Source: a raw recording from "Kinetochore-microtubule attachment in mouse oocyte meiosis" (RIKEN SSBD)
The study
The authors ask how the stability of kinetochore-microtubule attachments is regulated in space and time during meiosis I in mouse oocytes, and what part Aurora B and C kinases play.

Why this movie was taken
The set follows Aurora B/C activity in live oocytes with an H2B-tagged (chromatin-targeted) FRET sensor. The archive says 500 nM AZD1152, an Aurora kinase inhibitor, was added 1.5 h after nuclear envelope breakdown. The frame of addition and the stage at the first frame are not recorded, and this oocyte may be an untreated control. Left: confocal fluorescence, maximum projection of 5 planes 5 µm apart; green is the donor channel, magenta the acceptor channel, scaled separately, so hue is not a calibrated ratio. Right: transmitted light, middle plane. 47 frames, about 5.03 min apart, 0 to 231.3 min; 0.119 µm per pixel, each field 30 µm wide. Smoothed, gamma 0.8, fixed contrast per channel, bleaching uncorrected. Whole-field jumps are probably microscope re-centring.

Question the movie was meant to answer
Does the sensor's donor/acceptor balance on the chromosomes change over time, and if so, when?

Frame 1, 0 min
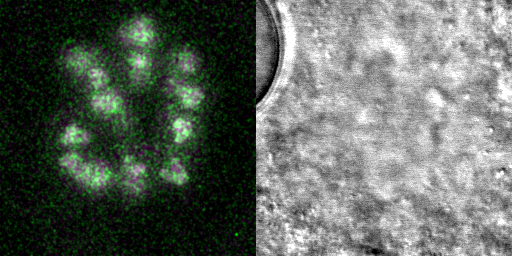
This mouse oocyte is probably in early prometaphase I, with its chromosomes condensed but not yet lined up. H2B carries the sensor onto the bivalents, the paired homologues held together by crossovers. About a dozen separate bodies or clusters form a ring roughly 17 by 20 µm across, around a signal-poor centre about 8-10 µm wide. A mouse oocyte has 20 bivalents, so some probably overlap or lie outside the five planes. Transmitted light shows no clear nuclear boundary or nucleolus, which fits nuclear envelope breakdown having already happened. The large smooth sphere beside the chromosomes is probably an oil droplet left by microinjection.

In mouse oocytes generally, microtubules self-organise into a bipolar spindle without centrosomes, and kinetochores gain stable attachments slowly, over hours. Aurora B and C phosphorylate kinetochore proteins and so weaken microtubule binding, allowing wrong attachments to be released.

The sensor is a substrate for these kinases. In the widely used chromatin-targeted design, phosphorylation lowers energy transfer, raising donor relative to acceptor, and an Aurora inhibitor reverses this [PMC4798973]. It reports the kinase-phosphatase balance at chromatin rather than at kinetochores specifically. Donor and acceptor both mark every body now, giving a starting point but no absolute activity. If AZD1152 is added, donor should fall relative to acceptor.

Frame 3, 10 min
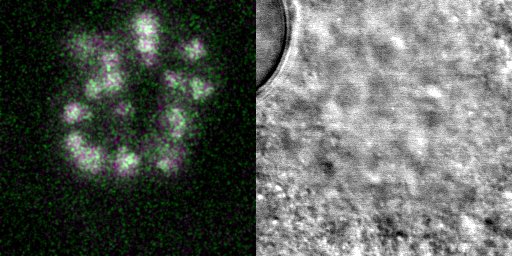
The bivalents are still being rearranged in prometaphase: they keep their ring around a mostly empty centre, with no sign of a metaphase plate. Much of their displacement is shared with the oil droplet, so it is drift or re-centring, but some is their own. Two neighbouring bodies close from about 3.5 to 2-2.5 µm apart, and a cluster on the opposite flank of the ring spreads into two lobes. A faint body becomes distinct inside the ring by 10 min, either moving inward or rising into the imaged planes. Early microtubules pushing on chromosome arms and tugging on weakly held kinetochores probably drive these small moves, though no spindle marker shows this.

The sensor is already losing phosphorylation across the whole chromosome set. Donor falls by about 9% while acceptor rises by about 12%, so the displayed donor/acceptor balance drops by nearly a fifth in 10 min. Opposite changes in the two signals are what increasing energy transfer produces; donor bleaching alone would not brighten the acceptor. Net dephosphorylation, as expected when Aurora B/C activity drops, is therefore the likeliest reading, although three time points cannot say whether the inhibitor caused it.

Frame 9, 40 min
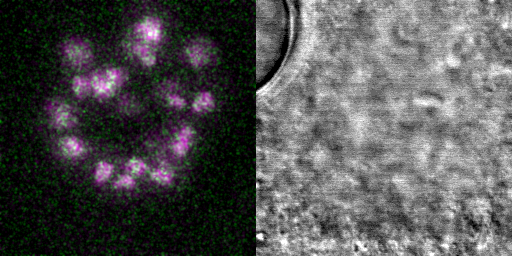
The bivalents are spreading outward and separating while still in prometaphase, as if something is growing inside their ring. From 10 to 40 min, the distance between bodies on opposite flanks widens from about 12 to 14-15 µm. A joined cluster on the flank farthest from the oil droplet breaks into distinct bodies by 30-35 min, whereas a group on the nearer side lines up and then gathers. In mouse oocytes, bivalents move along the surface of a round early spindle and collect as a belt around it [PMC12457643]. That probably explains the hollow centre, though the spindle is unlabelled. The faint inner body blurs and dims, probably near the edge of the imaged depth.

The main event is the sensor response. The displayed donor/acceptor balance, 1.39 at the start, passes its halfway point at about 14 min, reaches 0.90 at 20 min and 0.72 by 40 min, slowing as it goes. Donor is down about 35% and acceptor up about 25%, and every body shifts, so focus, bleaching of the donor or changes in a few bivalents cannot explain it. A second oocyte of the set falls in the same way over the same minutes, while two others stay flat, which also argues against bleaching and acceptor maturation. The chromatin is probably losing Aurora B/C phosphorylation to its phosphatases because the inhibitor is acting, although the record does not mark its addition.

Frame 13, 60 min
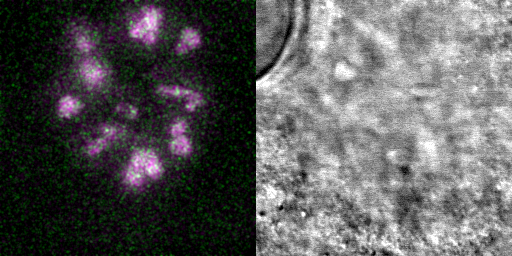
The bivalents now gather into fewer groups around the ring and some stretch, while the outward spread stops. Four separate bodies on the flank away from the oil droplet merge into one compact cluster by 60 min, and two near the droplet join by about 50 min. The ring is no wider than at 40 min, perhaps slightly narrower, and its centre stays largely empty, so there is still no plate.

Two neighbours on one side become a thin streak about 5 µm long, and opposite them another elongated body lies obliquely, pointing inward. In mouse oocytes, microtubules pulling homologous kinetochores towards opposite poles stretch bivalents like this. That could be starting here, but end-to-end overlap or tilting could look the same. Granule-poor cytoplasm around the chromosomes fits a spindle region that excludes organelles.

The sensor has reached a plateau: the donor/acceptor balance holds at about 0.70 from 45 to 60 min, half its starting value. Donor stops falling although imaging continues, which is further evidence that bleaching did not drive the decline. A smooth fall to a lasting low level fits Aurora B/C being inhibited and staying inhibited, with the sensor dephosphorylated over tens of minutes rather than in one step.

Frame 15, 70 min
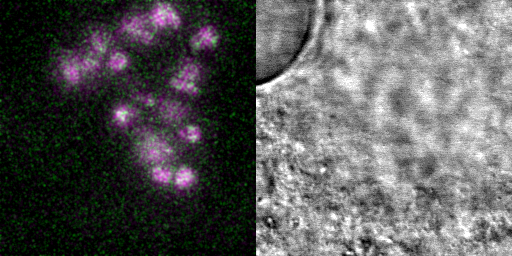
The bivalents lose the ring arrangement they have held so far, as one flank folds inward, mostly between 65 and 70 min. After allowing for the drift shared with the oil droplet, the compact body on that flank moves about 4 µm inward. The oblique body beside it joins the lower group by 65 min, and that group then becomes a diffuse mass plus two compact bodies. The part of the array away from the droplet narrows into a column, while the bodies nearest the droplet stay spread, so the whole is about 19 µm wide and there is still no plate.

Early spindle forces may be drawing bivalents off the ring. Alternatively, the whole array may be tilting, since several bodies blur, including a new one inside it, as if leaving focus.

The streak shortens into a compact body by 70 min, so the stretching I suggested at 60 min was brief or a matter of viewing angle, and is not evidence of lasting bipolar attachment. The sensor stays at its low plateau, with no recovery of phosphorylation, so the bivalents are probably rearranging with Aurora B/C activity already reduced.

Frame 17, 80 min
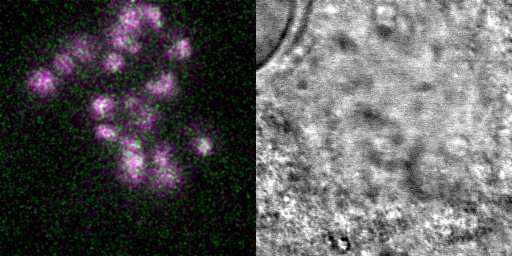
The bivalents are spreading apart again, so the inward folding I described at 70 min did not lead toward a plate. Two apparently trackable outlying bodies move progressively away from their neighbours. On the far flank, one increases its distance from the compact body across the array from about 8 to 13 µm. Below the oil droplet, another moves from about 5.5 to 9 µm from its inner neighbour. Since the spacing itself changes, stage drift cannot explain this.

The lower diffuse mass resolves into separate bodies and two elongated clusters, partly through a focus change. A pair on the far flank separates at 75 min, then overlaps again by 80 min.

This mobility shows that the bivalents are not held at a common equator. Microtubules, perhaps pushing on arms, are probably still redistributing them. Attachments could be weak, or firm but wrongly oriented, as expected if low Aurora B/C activity leaves errors uncorrected; no kinetochore or microtubule marker decides. A tilting array could produce some of the same movement. Individual bodies differ in donor/acceptor balance, but the average stays at the low plateau.

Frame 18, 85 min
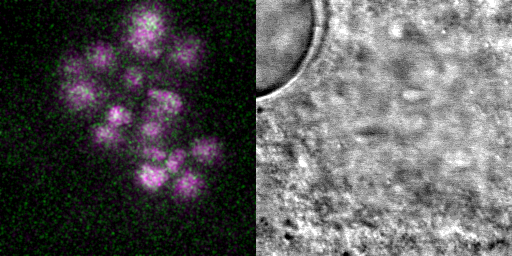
The bivalents are still being redistributed in prometaphase, but the outlying ones now move back toward the array. The body below the oil droplet returns from about 9 to 6.5 µm from its inner neighbour, and the far-flank outlier from about 13 to 11 µm from the compact body across the array. Assuming they are the same bodies, these shorter spacings are not due to the drift shared with the droplet. The spreading at 80 min was therefore one phase of back-and-forth motion, as expected if opposing spindle forces are not yet balanced; a turning array could contribute.

The two elongated lower clusters now resolve into about four bodies, and the compact pair nearby changes its orientation. There is still no plate.

Several bodies blur and dim in both sensor channels, which fits a focus shift rather than changed Aurora activity. The donor/acceptor balance stays at its low plateau, so phosphorylation has not returned.

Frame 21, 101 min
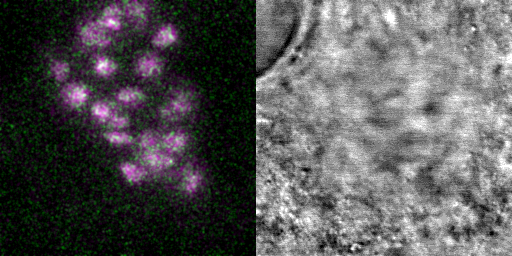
The bivalents are still changing partners in prometaphase, and their array stays elongated with no compact metaphase plate. About 17 or 18 bodies are now distinguishable, approaching the 20 bivalents expected, because the mass below the oil droplet resolves into three bodies by 96 min and a diffuse body on the droplet-side flank resolves at 101 min. Sharper focus helps, so not all of this is real separation.

Two inner bodies close to about 3 µm at 91 min, then separate to about 5 µm by 101 min. The lower group first draws together, then two of its members move from about 4 to 7 µm apart between 96 and 101 min. Such reversals show that these bivalents are not settled in balanced bipolar attachments, though spindle rotation could contribute.

An inner body remains elongated across the array from 91 to 101 min, longer than the earlier streak. Its homologues may be under tension, but a side-on view is equally possible, and most bodies stay compact.

The sensor's donor/acceptor balance shows no consistent shift across bodies, so the low phosphorylation state reached earlier persists.

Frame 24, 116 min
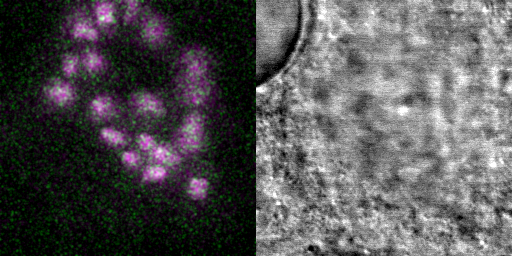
The bivalents open back into a ring around an empty centre, most quickly between 101 and 111 min. Two bodies facing each other across the array near the oil droplet move from about 5 to 11 µm apart by 111 min and about 12 µm by 116 min, assuming they are the same pair. Stage drift cannot change that spacing. A growing or reshaping microtubule mass, with motors on chromosome arms, probably pushes bivalents to its surface again; rotation of a belt-like array could expose the same hollow view.

The inner elongated body shortens by 106 min, which weakens my suggestion of sustained tension. The lower bivalents crowd together at 106-111 min, then resolve into about four bodies by 116 min, partly as focus sharpens. The flank away from the droplet becomes a blurred strip, probably overlapping bivalents. There is still no plate.

The donor/acceptor balance fluctuates around its low plateau without a trend, so there is neither a further drop in Aurora B/C phosphorylation nor a recovery.

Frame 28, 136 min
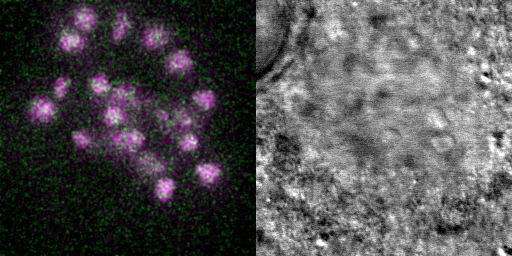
The bivalents spread further apart into separate bodies in prometaphase, and no plate forms. The blurred strip on the flank away from the oil droplet resolves by 121 min into three bodies, which supports overlapping bivalents there. The crowded lower group first draws into a curved row, then opens a gap by 126 min. Two of its outermost members, if followed correctly, separate from about 3.5 to 5.5 µm between 131 and 136 min.

The array widens from roughly 16 to 19 µm across, while several inner bodies form a looser group by 136 min, partly filling the hollow seen at 116 min. That rearrangement is abrupt, and the droplet changes focus with it, so tilting or a depth shift probably contributes. About 18 bodies are now distinguishable. Microtubules pushing on chromosome arms probably keep bivalents dispersed, with few or no kinetochore pairs pulled toward opposite poles, since the bodies stay compact.

Donor and acceptor remain mixed on all bodies, with the balance still at its low plateau and no change beyond frame-to-frame noise.

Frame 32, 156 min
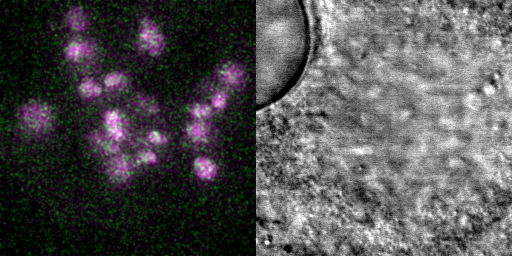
The bivalents sort into two groups with a cleared strip between them, but still form no metaphase plate. On the flank away from the oil droplet, about five bodies line up by 141 min in a row roughly 12 µm long, and this row persists to 156 min. The remaining bodies stay scattered or clustered opposite. Microtubules may be organising part of a belt around the spindle, seen nearly edge-on; the row holds too few bivalents for a plate. The groups' asymmetry and the absence of coordinated poleward movement argue against anaphase.

Mobility continues within the other group. The outermost body below the droplet, about 4 µm from a small neighbour at 136 min, becomes isolated: the neighbour is lost from view at 141 min, apparently returns about 4.5-5 µm away at 146-151 min, and is gone again by 156 min, leaving the outer body some 7 µm from any other. The lower bivalents crowd into two lobes at 146-151 min, then several compact bodies resolve. The changing focus of the droplet and bodies means tilting probably contributes, especially to the abrupt first step.

The donor/acceptor balance stays at its low plateau, so the bivalents are sorting without any return of Aurora B/C phosphorylation.

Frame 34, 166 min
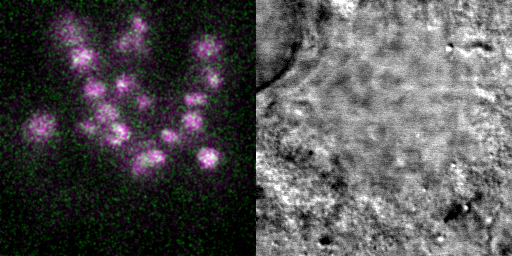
The bivalents lose the two-group arrangement of 156 min and now form a V-shaped array, open on the droplet side, so that sorting did not lead toward a plate or anaphase. An inner bivalent closes on the row opposite the droplet from about 5 to 3.5 µm by 161 min and 3 µm by 166 min, bridging the end of the cleared strip. The row itself lengthens from about 11 to 13 µm and straightens.

On the opposite flank, the elongated body persists at 161 min, but two bodies lie there by 166 min. It may therefore have been overlapping bivalents rather than one under tension, though identities are uncertain.

Microtubules probably still hold bivalents around the spindle surface, with the V a partial view of a belt. The droplet's edge blurs at 166 min, so tilting or a depth change probably contributes. Granule-poor cytoplasm still surrounds the array.

The sensor's donor/acceptor balance shows no consistent shift and remains about half its starting value, which fits lasting low Aurora B/C phosphorylation.

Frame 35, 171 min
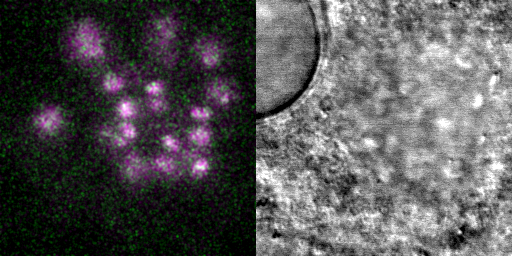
The bivalents rearrange again without forming a plate. The V of 166 min narrows and its lower end flattens, which supports reading it as a passing view of a mobile array. The two arms draw closer, with facing bodies going from about 12 to 10.5 µm apart, assuming they are the same ones. Two bodies inside the V close from about 3 to 2 µm, while one of them moves about 1 µm away from the nearer arm. The elongated body at the V's base resolves into two, about 3.5 µm apart, so it was probably overlapping bivalents rather than one under tension.

These unequal shifts are not simple stage drift. Microtubules probably still push and pull bivalents that lack balanced bipolar attachment. However, the droplet's edge sharpens and its outline enlarges while bodies on its side blur, so a change in depth or tilt probably contributes.

Donor and acceptor stay mixed on all bodies; the dimmer ones lose both signals together, which fits defocus rather than a further change in Aurora B/C phosphorylation.

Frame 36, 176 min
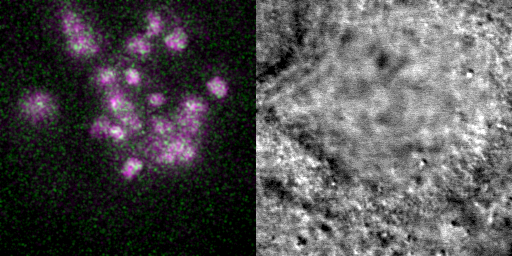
The bivalents remain dispersed in prometaphase without a plate, but much of this interval's change probably comes from imaging a different depth. The oil droplet's sharp outline vanishes from the middle plane, the upper bodies and one at the lower edge sharpen, and several on the flank away from the droplet blur into a joined mass. Apparent changes of partner here are therefore weak evidence of real movement.

The new plane is informative about the cytoplasm. A smooth, granule-poor zone roughly 20 µm or more across, bordered by granular cytoplasm, now underlies most of the array. This strengthens the earlier suggestion that the bivalents occupy a spindle region that excludes organelles, although microtubules are unlabelled. The outlying bivalent stays about 8 µm from its nearest inner neighbour, near the zone's edge, so it has not congressed.

Donor and acceptor remain mixed on sharp and blurred bodies alike, giving no sign of a chromatin-wide change in Aurora B/C activity.

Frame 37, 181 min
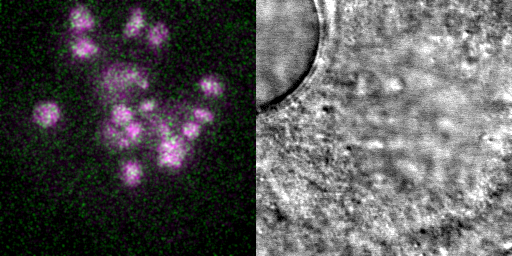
The bivalents remain dispersed around the spindle region with no plate, and most of this interval's change again comes from depth. The oil droplet's sharp edge returns to the middle plane while bodies swap sharpness: the blurred mass on the flank away from the lower group resolves into two bivalents about 3.3 µm apart, and a joined group opposite resolves into two about 2 µm apart, while two inner bodies dissolve into a diffuse patch. This supports treating the changes at 176 min as optical.

Some movement may be real. An apparent pair beside the droplet-side bodies keeps its 3 µm spacing but closes on them from about 9 to 6.5 µm, as if carried together; tilting could do the same. The outlier, now sharp, is still about 8-9 µm from its nearest inner neighbour and overlies granular cytoplasm, so it has not congressed and probably lacks bipolar attachment. The granule-poor zone looks smaller here, so its extent depends on the plane.

The donor/acceptor balance shows no consistent shift from its low plateau, so phosphorylation has not recovered.

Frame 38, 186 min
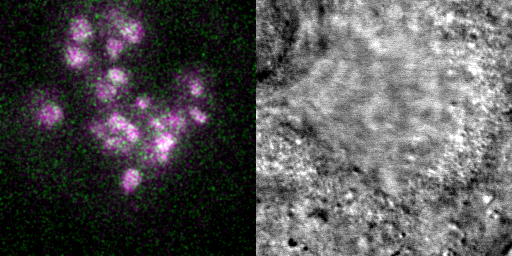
The bivalents remain dispersed in prometaphase with no plate, although one movement now looks more convincingly real. The pair that was closing on the droplet-side bodies has apparently continued: its nearer member lies about 4.5 µm from them, after 9 µm at 176 min and 6.5 µm at 181 min, while the pair keeps close to 3 µm spacing. If identities are correct, this steady approach across alternating focal depths favours microtubules carrying the two along together, although a turning array could still produce it.

Much else is again depth. The oil droplet's sharp edge is lost, and the inner diffuse patch resolves into two bodies about 2 µm apart, so nothing had dissolved. The granule-poor zone again spans roughly 20 µm, with granular cytoplasm at its border, supporting an organelle-excluding spindle region. The outlier, now blurred, lies near that border and has not clearly congressed.

Both sensor signals brighten slightly together, as better focus would do, while their balance keeps to the low plateau; Aurora B/C phosphorylation shows no recovery.

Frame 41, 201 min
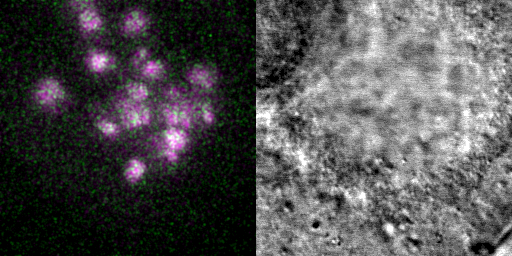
The bivalents keep exchanging neighbours in prometaphase, with no metaphase plate or coordinated poleward movement. Within the apparent inner pair, spacing widens steadily from about 2 to 3 µm, while one member closes on a small body nearer the droplet from about 3.5 to 2 µm. This gradual separation is not shared stage drift and suggests that forces on neighbouring bivalents are uncoordinated, as expected without balanced bipolar attachments; a tilting array could add to it.

The pair I described as carried together toward the droplet side does not hold up: its spacing opens from about 2.7 to 4 µm and its approach is not sustained. The lower cluster blurs, then one body becomes distinct beside it, mostly a focus effect. The outlier remains isolated, about 7 µm from its nearest distinct neighbour, so it has not congressed. The granule-poor zone persists beneath the array, and the oocyte's edge now shows beyond the granular cytoplasm, about 12 µm from the nearest bivalents, so the spindle region lies off-centre in the cell.

Donor and acceptor remain mixed at the low plateau, without a shared shift.

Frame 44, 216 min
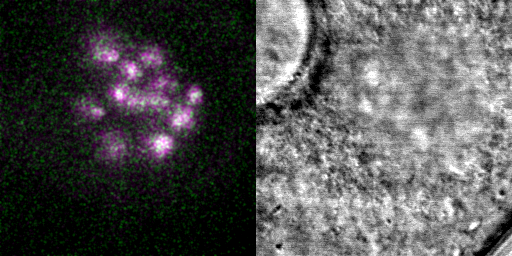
The bivalents remain dispersed in prometaphase, and the sudden compaction at 216 min is not convincing evidence of congression. At 206-211 min about 17 bodies are distinguishable over roughly 18 µm. Only about 11 or 12 remain at 216 min, spanning about 12-13 µm, just as the oil droplet's sharp edge returns, so the imaged depth has probably changed. Total donor and acceptor signal both drop by about a fifth in that one frame, as they would if bivalents left the imaged planes. The outlier keeps its isolation to 211 min, then has no clear counterpart; it has probably left the planes too rather than joined the others.

Three inner bodies form a loose row at 211 min and blur into a band about 5 µm long by 216 min. The band is probably overlapping bivalents, and too few for a plate. Two lower bodies about 2 µm apart at 206 min appear as one compact body from 211 min on, across the depth change, so they may have drawn together or turned into line.

The donor/acceptor balance is unchanged by the loss of signal and stays at its low plateau, so the event is not a change in Aurora B/C phosphorylation.

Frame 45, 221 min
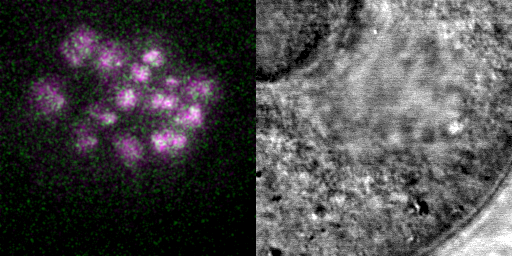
The bivalents are dispersed around the spindle region, so the compaction at 216 min was not congression. About 14 bodies are now distinguishable and the array again spans about 18 µm, just as the oil droplet's sharp bright edge is lost, which ties this reversal to imaging depth. A body reappears about 6 µm from its nearest neighbours, matching the outlier's isolation at 201 min; it had probably left the imaged planes without joining the others.

The inner band resolves into a separate body and a short elongated one about 4 µm apart, supporting overlapping bivalents. The single lower body is now two lobes about 2 µm apart, which weakens my suggestion that two bivalents had really drawn together.

The granule-poor zone is clear again in this plane, with granular cytoplasm along its border. After more than 3.5 h, the lack of a plate probably reflects bivalents that are still not stably bipolar, whether their attachments are weak or firm but wrongly oriented.

Donor and acceptor recover together with focus and keep the same low balance, as expected if Aurora B/C inhibition is maintained.

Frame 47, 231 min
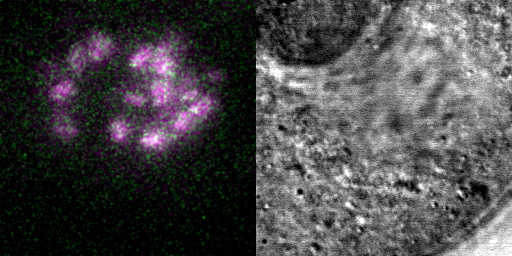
The bivalents end the recording still in prometaphase, with no plate or coordinated poleward movement. They reopen into a partial ring, with an arc of about four bodies facing a looser inner group across a mostly empty gap.

If followed correctly, the outlier is less isolated: its lower neighbour closes from about 6 to 4 µm by 226 min and stays near there. By 231 min another body lies about 4.4 µm away on its other side, perhaps resolved from the large blurred one. The droplet's edge sharpens at 231 min, so depth or tilt could account for part of this. The array still spans about 18 µm and three lower bodies form only a short row, so this is not congression. Microtubules probably still hold bivalents around the spindle surface without lasting bipolar attachment, which fits lost Aurora-dependent correction, although stress or slow progression could contribute.

Across the movie, the one consistent sensor change was the early fall in donor/acceptor balance to about half by 40-45 min, with donor dimming while acceptor brightened. It never recovered. That is the pattern of a sustained loss of Aurora B/C phosphorylation, not of bleaching.

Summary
In mouse oocytes, microtubules self-organise into a spindle without centrosomes, bivalents gather as a belt on its surface, and spindle elongation then stretches and aligns them [PMC12457643]. Aurora B/C phosphorylation keeps attachments releasable, so errors can be corrected. The H2B sensor reports kinase-phosphatase balance at chromatin; the spindle is unlabelled. Here, about a dozen bodies or clusters of condensed bivalents ringed an empty centre at 0 min. Within 40-45 min the sensor lost about half its donor/acceptor balance and stayed there. Meanwhile the bivalents spread until 40 min, regrouped by 60 min and folded inward by 70 min. From then on they repeatedly dispersed and regrouped: outliers moved out at 80 min and back at 85 min, the ring reopened by 116 min, and a row faced a scattered group at 141-156 min. Apparent compaction at 216 min reversed at 221 min with focus. The movie ends at 231 min in a partial ring, with compact bivalents and no plate or anaphase. Bipolar attachment was probably not achieved, although tilting and depth changes produced some apparent motion.

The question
Yes, the balance changes, once and early. As displayed, donor/acceptor falls from 1.39 at 0 min to 1.13 at 10 min, 0.90 at 20 min and 0.71 by 45 min, halfway at about 14 min, then stays between 0.64 and 0.73 to the end. Donor drops about 35% while acceptor rises about 25%, on every body. Bleaching or defocus would not do this, and donor stops falling while imaging continues. In this sensor design the direction means net dephosphorylation: uninhibited dividing cells show high phosphorylation and low energy transfer [PMC4798973]. In mouse oocytes AZD1152 strongly reduces an Aurora B/C mark on histone H3 [PMC12214816]. A second oocyte of the set (L13) falls alike over the same minutes; two others (L3, L18) stay flat. Scaling each movie by its background noise, a rough method, puts L3 near this oocyte's starting level and L18 near its plateau. The movie therefore very probably shows Aurora B/C inhibition beginning at or just before the first frames and lasting over 3 h. The addition time is not recorded, so the drug as cause is inferred. The absolute extent of inhibition is unknown.

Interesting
1. After the sensor fell, the bivalents moved for over 3 h without aligning and stayed compact (median length-to-width about 1.4). In L3, whose sensor stayed flat, they were stretched (about 2.0) and gathered into a compact array. Without Aurora B/C, attachments may become firm but remain wrongly oriented; in Sgol2-deficient oocytes AZD1152 increased kinetochore fibres [PMC3816256]. Weak attachment, a poorly bipolar spindle or a different stage could also explain it. I am confident of the missing plate and stretch, not of the cause. Labelling microtubules and kinetochores, with cold-stable fibre counts in stage-matched treated and control oocytes, would test it.

2. One bivalent became isolated from 141-156 min, lay about 8 µm from its inner neighbours at 176-181 min, seemed isolated to 211 min, then gained close neighbours by 226-231 min. It may have lacked bipolar attachment and been captured late. The isolation is fairly secure; identity and capture are not. Deeper z-stacks with centromere tracking would test this.

3. The oocyte's edge enters the field at 186-191 min and stays to the end, about 12 µm from the nearest bivalents at 201 min, 9 µm at 221 min and 11 µm at 231 min. Re-centring can bring the edge into view but cannot change that spacing. There is no steady approach, so spindle migration toward the cortex is not shown; the variation is small enough to be depth. Wide-field imaging with a membrane marker, with and without actin inhibition, would tell.

